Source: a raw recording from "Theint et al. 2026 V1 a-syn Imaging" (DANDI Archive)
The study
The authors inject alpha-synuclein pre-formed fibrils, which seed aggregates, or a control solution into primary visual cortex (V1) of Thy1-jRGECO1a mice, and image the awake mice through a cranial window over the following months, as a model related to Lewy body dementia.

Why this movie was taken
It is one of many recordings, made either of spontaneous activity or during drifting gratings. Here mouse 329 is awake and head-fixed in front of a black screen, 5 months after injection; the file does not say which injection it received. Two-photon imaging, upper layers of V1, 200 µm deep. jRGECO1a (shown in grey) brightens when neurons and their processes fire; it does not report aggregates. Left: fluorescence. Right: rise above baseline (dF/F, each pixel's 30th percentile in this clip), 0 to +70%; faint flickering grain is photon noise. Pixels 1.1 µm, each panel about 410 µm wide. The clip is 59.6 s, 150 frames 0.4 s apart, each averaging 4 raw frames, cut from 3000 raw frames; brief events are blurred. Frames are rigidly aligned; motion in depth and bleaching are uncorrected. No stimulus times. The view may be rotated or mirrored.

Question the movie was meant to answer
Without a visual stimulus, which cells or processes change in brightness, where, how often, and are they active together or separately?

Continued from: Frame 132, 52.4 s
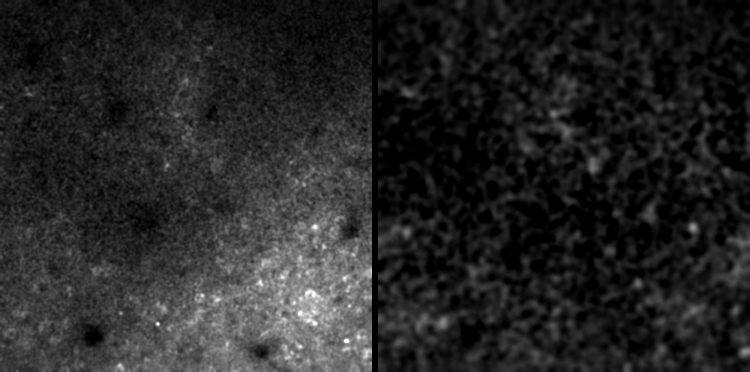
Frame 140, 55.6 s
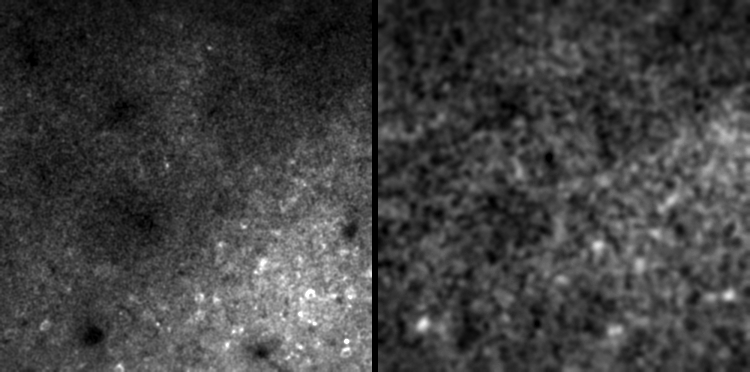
The network rises, recruits many neurons at once, drops into quiet, and then enters a larger field-wide rise. At 52.8 s the neuropil is clearly raised, with a strongly active soma beside a cluster-side vessel and smaller responses in the opposite corner. At 53.2 s, as the mesh begins to fall, about seven or more scattered somata are active together, including a pair about 30 µm apart in that corner that was also co-active at 34.8 s. They may share a local input. By 53.6 s most are quiet, but one ring-shaped member of the pair stays active and strengthens at 54.0 s, probably by spiking independently of common input. It fades by 54.8 s, is absent at 55.2 s, then returns at the same site at 55.6 s, which suggests repeated firing.

A dim-region neuron brightens at 54.4 s close to the 52.4 s spot, possibly the same cell, and leaves a trace at 54.8 s.

A modest mesh rise peaks at 54.8 s. A cluster-margin soma fires with it and becomes more intense at 55.2 s as the neuropil sinks, then leaves a weaker signal at 55.6 s, as a burst and calcium clearance would. The mesh then rises everywhere, most on the cluster side, probably under shared recurrent or arousal-related input. The main ring holds, so depth motion is probably small.

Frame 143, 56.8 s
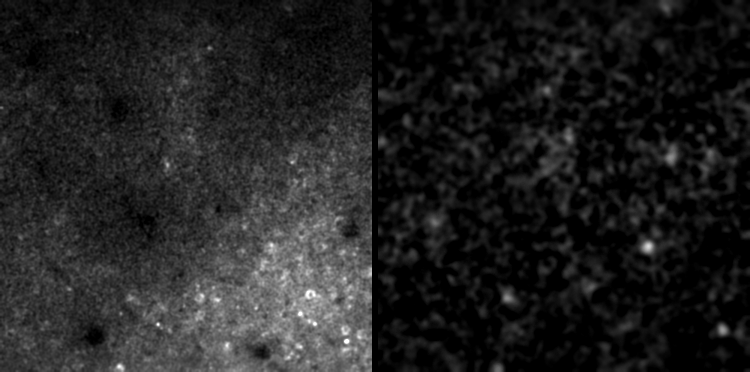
The shared rise ends in two steps, and several neurons show the gradual decay expected of real firing. The neuropil drops sharply at 56.0 s to a level still well above rest, is held or slightly lifted at 56.4 s, and falls to a small fraction of its peak by 56.8 s, probably as common input weakens, briefly renews and then stops while calcium is cleared.

The ring-shaped neuron in the corner opposite the cluster brightens further at 56.0 s while the mesh falls, weakens at 56.4 s and is gone by 56.8 s. This course strengthens the case that its return was renewed spiking. Two cluster-side somata about 40 µm apart become active together at 56.4 s and leave traces at 56.8 s, perhaps through a shared local input.

A dim-region soma is intense only at 56.4 s; a short burst can fade this fast with the sensor's decay in these mice. A cluster-margin neuron, faint at 56.4 s, brightens as the mesh subsides, probably independently of the common drive. The main ring and fixed spots hold, so depth motion need not explain the last drop, though slight movement cannot be excluded.

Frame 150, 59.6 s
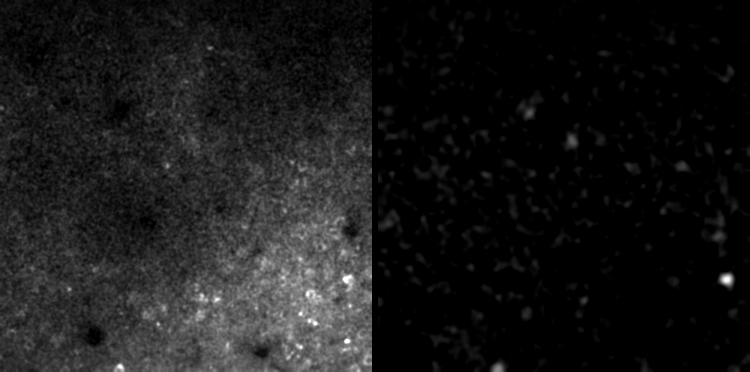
The network makes one last modest shared rise, falls to near silence, and ends with one neuron strongly active as a weak second rise subsides. At 57.2 s the neuropil lifts across the field, with separated somata active at the cluster margin and opposite edge. The margin neuron from 56.8 s leaves a trace, as calcium clearance would. By 57.6 s the mesh is falling, last outside the cluster, and by 58.4 s almost nothing is above baseline, comparable to 30.4 s.

The mesh rises again at 59.2 s, then drops as a cluster-edge neuron becomes intensely active at 59.6 s, also in raw fluorescence. A weak spot occupied that site at 57.6 s, suggesting repeated firing. The main ring and the fixed bright spots remain recognisable, so firing is more likely than a focal shift.

Over the minute, individual neurons mostly fire briefly in changing combinations, while the neuropil repeatedly rises together, probably under shared input. Many sites fire more than once, and about ten cells are active together at 34.8 s, so firing is neither fully independent nor one fixed ensemble. Brief movement, clearest at 10.8 and 29.2 s, affects some frames, but most one-frame changes fit the sensor's fast decay.

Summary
Excitatory neurons in V1 keep firing without a visual stimulus, driven by recurrent input and probably arousal. Spikes admit calcium, jRGECO1a brightens in somata and processes, and the signal fades as calcium is cleared. Here the network alternated between near silence (3.2, 16.4, 28.8–30.4, 41.6–42.8, 58.0–58.8 s) and field-wide neuropil rises lasting from one frame to nearly three seconds (for example 6.4, 9.6, 20.0–22.4, 39.2, 43.6, 55.6 s). Neuropil activity was highest in the first 28 s, low from 28 to 48 s and intermediate afterwards. Scattered neurons fired within the rises, most strikingly about ten somata together at 34.8 s, but others fired in quiet, such as a vessel-side neuron at 46.0–46.8 s. The active set kept changing. Most somata brightened for a single frame and kept about a third of their signal in the next, which suits the 0.11–0.18 s half-decay reported in Thy1-jRGECO1a V1 cells (PMC6181368). Fast disappearance is therefore not evidence of movement. Fixed bright spots kept their brightness through most rises and falls; movement was clear only briefly (streaks at 10.8 s, blur at 29.2 s), though slight shifts in depth remain possible.

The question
Largely answered. Somata changed across the whole field, including the dim region, usually for one or two frames. The neuropil rose together about 20 to 26 times, depending on how small a rise is counted, or roughly every two to three seconds. Somata were mostly active separately or in small, changing groups: one neuron near quiet at 0.0 s, widely spaced cells at 43.6 s, nearby cells at 28.0 s. The number of active somata was moderately related to the neuropil (r about 0.5), and the 34.8 s group was larger than independent timing of the same events would usually give. The 10.4 s frame shows a neuropil rise with almost no strong somata; 46.8 s shows a strong soma in quiet neuropil. Spike rates per cell and millisecond synchrony cannot be read from 0.4 s averages, and out-of-focus light makes the neuropil look more uniform than it may be. Nothing here indicates which injection was given.

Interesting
1. Neuropil and somata can dissociate. The neuropil rises with few strong somata at 10.4 s, while about ten somata fire under only a modest rise at 34.8 s. Many axons may carry input from cells outside this plane, and local neurons follow partly separate drives. Fairly sure of the dissociation, unsure of its cause. Test: image several depths rapidly, with pupil, running and field-potential recordings.

2. Many sites recur: roughly three quarters of the clearest soma sites were active more than once. One cluster cell fired at 0.4, 9.6, 19.6, 32.0 and 44.4 s, a dim-region soma at 13.2, 16.8 and 20.8 s, and a corner pair about 30 µm apart was co-active at both 34.8 and 53.2 s. These are probably repeatedly firing neurons. Fairly confident for single sites, low confidence that the pair is functionally linked. Test: record for longer with a calcium-independent structural label and test pairwise correlations.

3. Several small spots in and near the cluster stay bright throughout, and their extra brightness does not follow the field-wide rises. Some could be lysosomal sensor, which accumulates in Thy1-jRGECO1a mice (PMC6181368) and coincided with LAMP-1 after viral expression (PMC4846379), or lipofuscin. Sure they persist, unsure what they are. Test: image unlabelled littermates, compare emission spectra, and stain the same tissue for LAMP1.

